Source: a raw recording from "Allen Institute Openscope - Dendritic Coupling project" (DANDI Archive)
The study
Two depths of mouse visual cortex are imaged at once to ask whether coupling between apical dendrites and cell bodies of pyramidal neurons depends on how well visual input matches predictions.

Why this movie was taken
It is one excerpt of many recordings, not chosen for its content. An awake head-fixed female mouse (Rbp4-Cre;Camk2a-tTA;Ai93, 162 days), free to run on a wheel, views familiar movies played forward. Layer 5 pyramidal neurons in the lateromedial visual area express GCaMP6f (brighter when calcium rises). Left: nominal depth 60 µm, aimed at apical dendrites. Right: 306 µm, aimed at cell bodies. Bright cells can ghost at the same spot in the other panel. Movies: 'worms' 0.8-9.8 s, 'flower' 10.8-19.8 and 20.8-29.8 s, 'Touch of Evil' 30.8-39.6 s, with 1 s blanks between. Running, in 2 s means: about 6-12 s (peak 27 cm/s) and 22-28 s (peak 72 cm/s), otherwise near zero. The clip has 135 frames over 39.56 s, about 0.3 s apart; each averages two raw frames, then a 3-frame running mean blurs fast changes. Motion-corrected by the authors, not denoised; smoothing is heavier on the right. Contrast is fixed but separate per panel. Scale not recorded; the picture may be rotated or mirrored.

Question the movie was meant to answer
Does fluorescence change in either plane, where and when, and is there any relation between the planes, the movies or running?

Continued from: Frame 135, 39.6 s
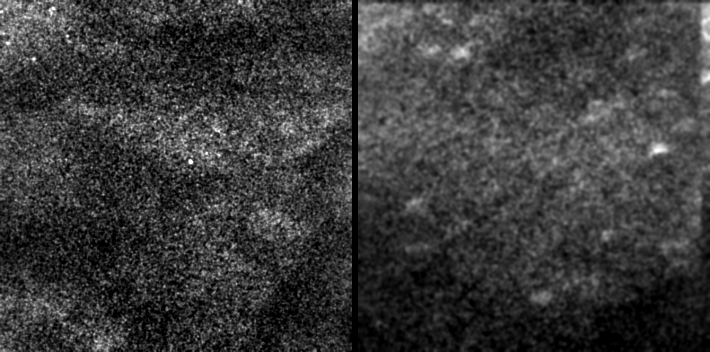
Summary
Layer 5 pyramidal neurons receive feedforward and local input near the soma and feedback in the tuft. Spikes and dendritic events admit calcium, which GCaMP6f reports until pumps and exchangers clear it.

In the deeper plane, somata or trunk cross-sections and a few processes brightened for about one to three seconds, mostly at different times. One cell near the dark margin peaked at 8.9 s during running; two neighbours were bright at 29.2 s, after running stopped. A synchronous group of four structures, including the slanted process, lit up after both "flower" onsets (about 10.9-11.8 and 21.0-21.8 s). Later "flower" events repeated too: one cell fired about 3 s in (13.6 and 24 s), another about 6.3 s in and again late (17.1 and 19.5 s; 27 and 29.2 s). The event at 38.4 s was in another process, running through the bright pair. The fork and bright pair were visible throughout, with one pair member rising at 3-5 and 38 s.

The tuft plane kept a weak haze with brief branch events. Several small sites lit together at 8.0 s and again at 24.2-25.1 s. Reshaped processes suggest small depth shifts.

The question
Partly answered. Fluorescence clearly changes in the deeper plane: compare 8.9, 21.6 and 29.2 s with 0.0 and 39.6 s. Deep activity is related to the movie: the two "flower" showings give matching sequences only when aligned in movie time, also with the opening left out, while "Touch of Evil" shows no such match and "worms" only a weak one. Repeatable, sparse episodes during a natural movie are known from V1 (PMC8397750). Active area was about twice as large during running, but two runs cannot be separated from movie content, and the repeats occurred at rest and running. Between planes, many tuft signals copy bright deep structures at a fixed small offset, as ghosts do. Others have no deep match; one thin tuft branch rose with the deep group at both "flower" onsets (11.2 and 21.3 s). That is synchrony between planes, which shared visual drive could explain; no trunk shows that any tuft and deep structure belong to one cell. The haze of both planes also drifted together (r = 0.83), which motion, blood or light leak could cause. Coupling is neither shown nor excluded.

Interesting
1. Deep structures repeated their order across both "flower" showings, not only at the opening. Confidence: moderate to high for the repeat, low for which scene feature drives it, with two showings. Test: many repeats, shuffled scenes and correction for depth motion.

2. The same scattered tuft sites lit together twice without a deep match. In other V1 work, branches of one layer 5 tuft rise almost in unison and nearly all tuft events are also seen at the soma (PMC6974354), so these may be one tuft whose trunk misses this deep field. Confidence: moderate for the repeat, low for one cell; both fell during running. Test: a z-stack tracing each site down to its trunk and soma.

3. Most deep signals are compact spots and processes, but at least one ring-shaped cell (34 s) looks like a true soma. The plane probably mixes somata with trunks, so comparisons with the tuft may mean different things for different spots. Confidence: moderate, since smoothing and unknown scale limit it. Test: the same z-stack.

